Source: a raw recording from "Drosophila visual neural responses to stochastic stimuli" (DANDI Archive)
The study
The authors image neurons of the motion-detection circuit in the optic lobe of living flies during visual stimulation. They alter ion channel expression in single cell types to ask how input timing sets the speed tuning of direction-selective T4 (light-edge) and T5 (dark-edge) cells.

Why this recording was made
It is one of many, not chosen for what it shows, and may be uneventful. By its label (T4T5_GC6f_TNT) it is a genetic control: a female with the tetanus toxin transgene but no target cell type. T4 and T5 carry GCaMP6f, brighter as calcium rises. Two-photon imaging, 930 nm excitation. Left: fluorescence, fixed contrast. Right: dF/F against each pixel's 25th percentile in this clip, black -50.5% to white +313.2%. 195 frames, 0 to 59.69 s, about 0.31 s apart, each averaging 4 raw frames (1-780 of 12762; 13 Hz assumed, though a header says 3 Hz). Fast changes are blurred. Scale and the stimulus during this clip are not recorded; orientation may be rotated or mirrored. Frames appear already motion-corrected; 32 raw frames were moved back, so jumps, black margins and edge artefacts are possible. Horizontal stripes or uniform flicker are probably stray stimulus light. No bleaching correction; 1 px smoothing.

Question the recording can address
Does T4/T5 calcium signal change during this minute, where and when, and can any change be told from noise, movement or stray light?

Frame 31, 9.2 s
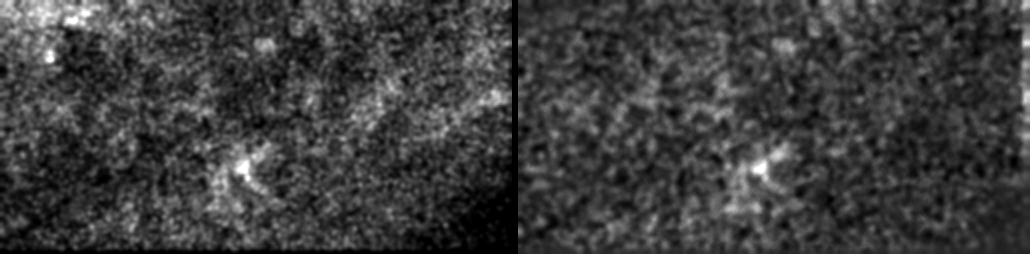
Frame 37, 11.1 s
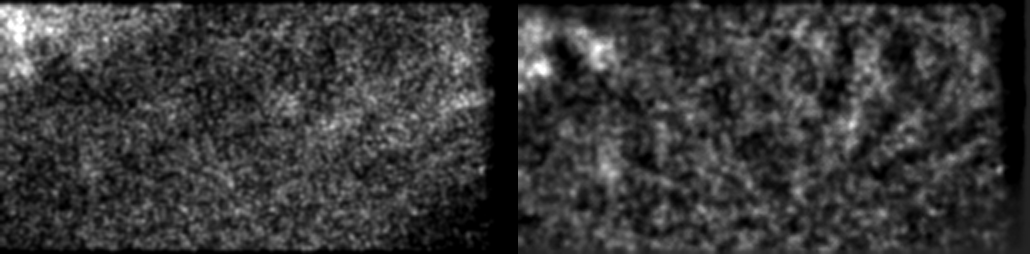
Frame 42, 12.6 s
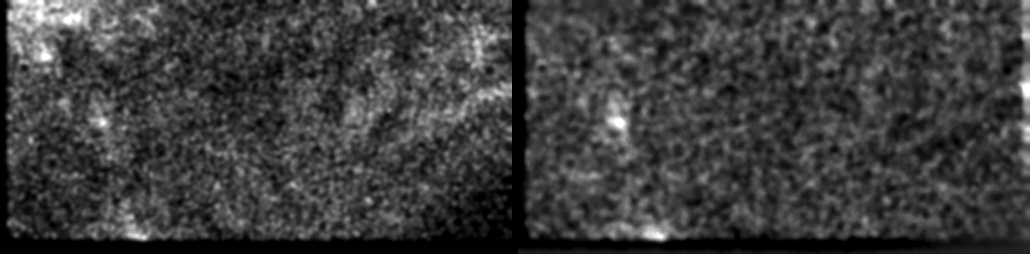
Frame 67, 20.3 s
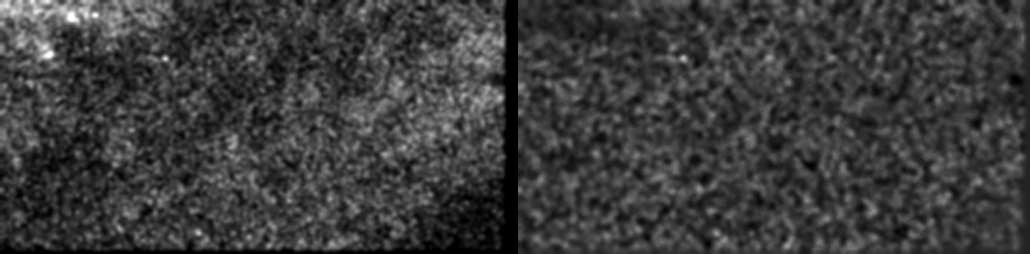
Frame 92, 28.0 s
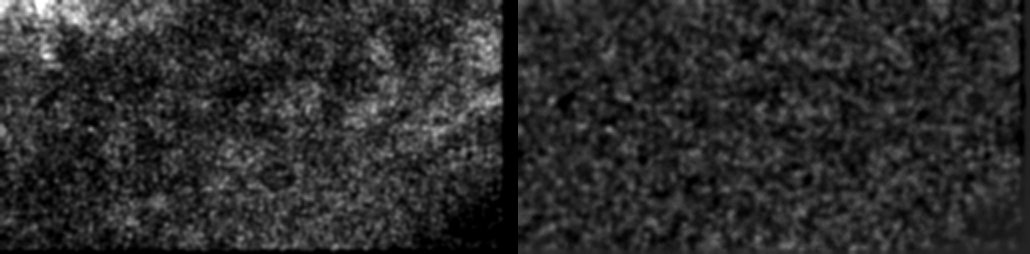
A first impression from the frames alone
Only half of the map reverses: the front always leaves the node toward the oblique processes, but runs both ways on the other side. At 9.2-9.8 s and 33.2-34.2 s, signal passes from the node to the oblique processes and then to the border; at 59.1-59.7 s it heads the same way before the clip ends. On the other side it runs from edge to node in the first and third sweeps, and from node to edge in the second. Reversing one edge across one retinotopic map should reverse the whole path. The constant half and the reversing half may therefore belong to different layers or neuropils whose maps run differently, or the second stimulus may expand outward. Both halves are seen; the cause is unknown.

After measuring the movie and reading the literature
Half the fly's motion map seems to reverse
In one fly, three waves of nerve-cell signal left a central spot toward the right while the left side ran outward in one wave and inward in another, but a faint, overlooked later wave suggests that two different fronts were compared, so the apparent half-reversal may not be a property of the brain's map.

First, what cannot be tested: no stimulus directions, scale or anatomy come with this clip, and the source paper could not be opened. The claim rests on one fly and three sweeps, and 0 of 5 other movies clearly show it.

T4 and T5 cells form ordered maps of visual space, so a moving edge should light a moving front. The first reader noted that the front always leaves a node to the right, while on the left it runs inward, outward, then inward.

The right side holds in 3 of 3 sweeps, the last incomplete, although neighbouring places are often tied at this frame rate. On the left, two directions are firm: outward in sweep 2 (r2 0.97) and inward in sweep 3, before the node lights. In sweep 1 the left evidence is a dim border strip; the far-left tissue that was brightest in sweep 2 was silent in sweeps 1 and 3. So the observation is partly confirmed.

Other flies suggest why. Stray light cycles at nearly the same times in the four other movies where it could be read, so a common protocol is likely. In two flies the first two bright sweeps are mirror images: peak times sum to about 155 at each place. I used that sum as a test. The left side of the main movie has a weak later front in sweep 1, running inward at frames 42, 43 and 44, and 6 of 6 left regions peak within one frame of the mirrored time; the mean signal, 2.51 sd, exceeds the null maximum of 0.96. But the far-left region has no signal there, no region passed a stricter rule, and the window was chosen after looking. The right side fails this test: 1 of 3 regions, mean not above chance.

The likeliest account is therefore that two fronts were mixed: the left partner of sweep 2 is the late front, not the early one the reader paired (about 50%). What the early front is remains unknown. Edges along different axes on obliquely cut maps come next (about 33%) and may be part of the same answer; one other fly shows a front that turns by some 80 degrees rather than reversing. Maps of opposite sign, as the chiasm gives, are not enough, since each still reverses its own path.

Movement, stray light, registration and frame averaging are unlikely to have made the order: it survives without registration, though averaging gives ties and the excerpt cuts sweep 3.

T4/T5 retinotopy and recordings with moving edges are known (PMC8769539). What is left is one description, without a new rule.

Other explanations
(1) Differently oriented (for example orthogonal) edges on obliquely cut maps: about 33%, and compatible with the first account. For: rec_15982306 gives fit angles 10, 92 and 58 deg in one patch, a turn rather than a reversal; right side of the main movie sums to 143, not 155. Against: two other flies reverse between the same two sweeps; the main left side fits 155; no direction log.
(2) Sweep 2 expands from the node: about 6%. For: it leaves both ways at once. Against: one-way fronts in two other flies at those frames.
(3) Two neuropils or layers with opposite maps under one reversed edge, the reader's first cause: about 4%. For: the chiasm inverts the anteroposterior axis between medulla and lobula. Against: a map of either sign still reverses its own path.
(4) Fibre bundles rather than a columnar map on the right: about 4%; oblique look only, no anatomy.
(5) Movement, focus, stray light or processing: about 3%. Shifts are small at the fronts, order survives without registration, stray light is field-wide and subtracted. Averaging of 4 raw frames can make ties (node/R1/R2) but not invert the 1-5 frame order; the excerpt cuts sweep 3; frames 37-40 hide possible left signal. Projection is not involved: a single plane is shown.

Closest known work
Nearest opened: PMC8769539 (passages): GCaMP6f in T4/T5 axon terminals, ON and OFF edges in eight directions, T4/T5 retinotopic with gradual direction tuning. Same cells, indicator and kind of stimulus; in the passages read, no front path that reverses on one side only. Left as new: only this single-fly description. PMC6797552 (opened, passages): second optic chiasm, anteroposterior inversion between medulla and lobula; anatomy only. PMC5047565 (opened, passages): regions of T4/T5 terminals lit by cardinal and diagonal motion; regions, not fronts. PMC12488493 (opened, passages): eye-to-medulla map and non-cardinal T4b directions; EM and electrophysiology. PMC6338461: seen in search only.

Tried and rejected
Dark sweeps: almost no signal in the main movie. Node direction fits in sweeps 1 and 2: r2 0.01 and 0.11, unusable. Late sweep-1 event under a stricter 4 sd rule: no region passed, which counts against it; it stands only with patches and pooling. All 10 regions pooled: 8 of 10 hits, but one of 38 null windows also had 8, so the hit count alone is weak; the mean z (2.07 against a null maximum of 0.71) is not matched. Right four with node: mean z 1.41, matched by 1 of 38; hits 2 of 4, matched by 23 of 38. My first account put orthogonal edges first at 60%; lowered after this test. Searches for the edge protocol and for partial reversal found nothing open.

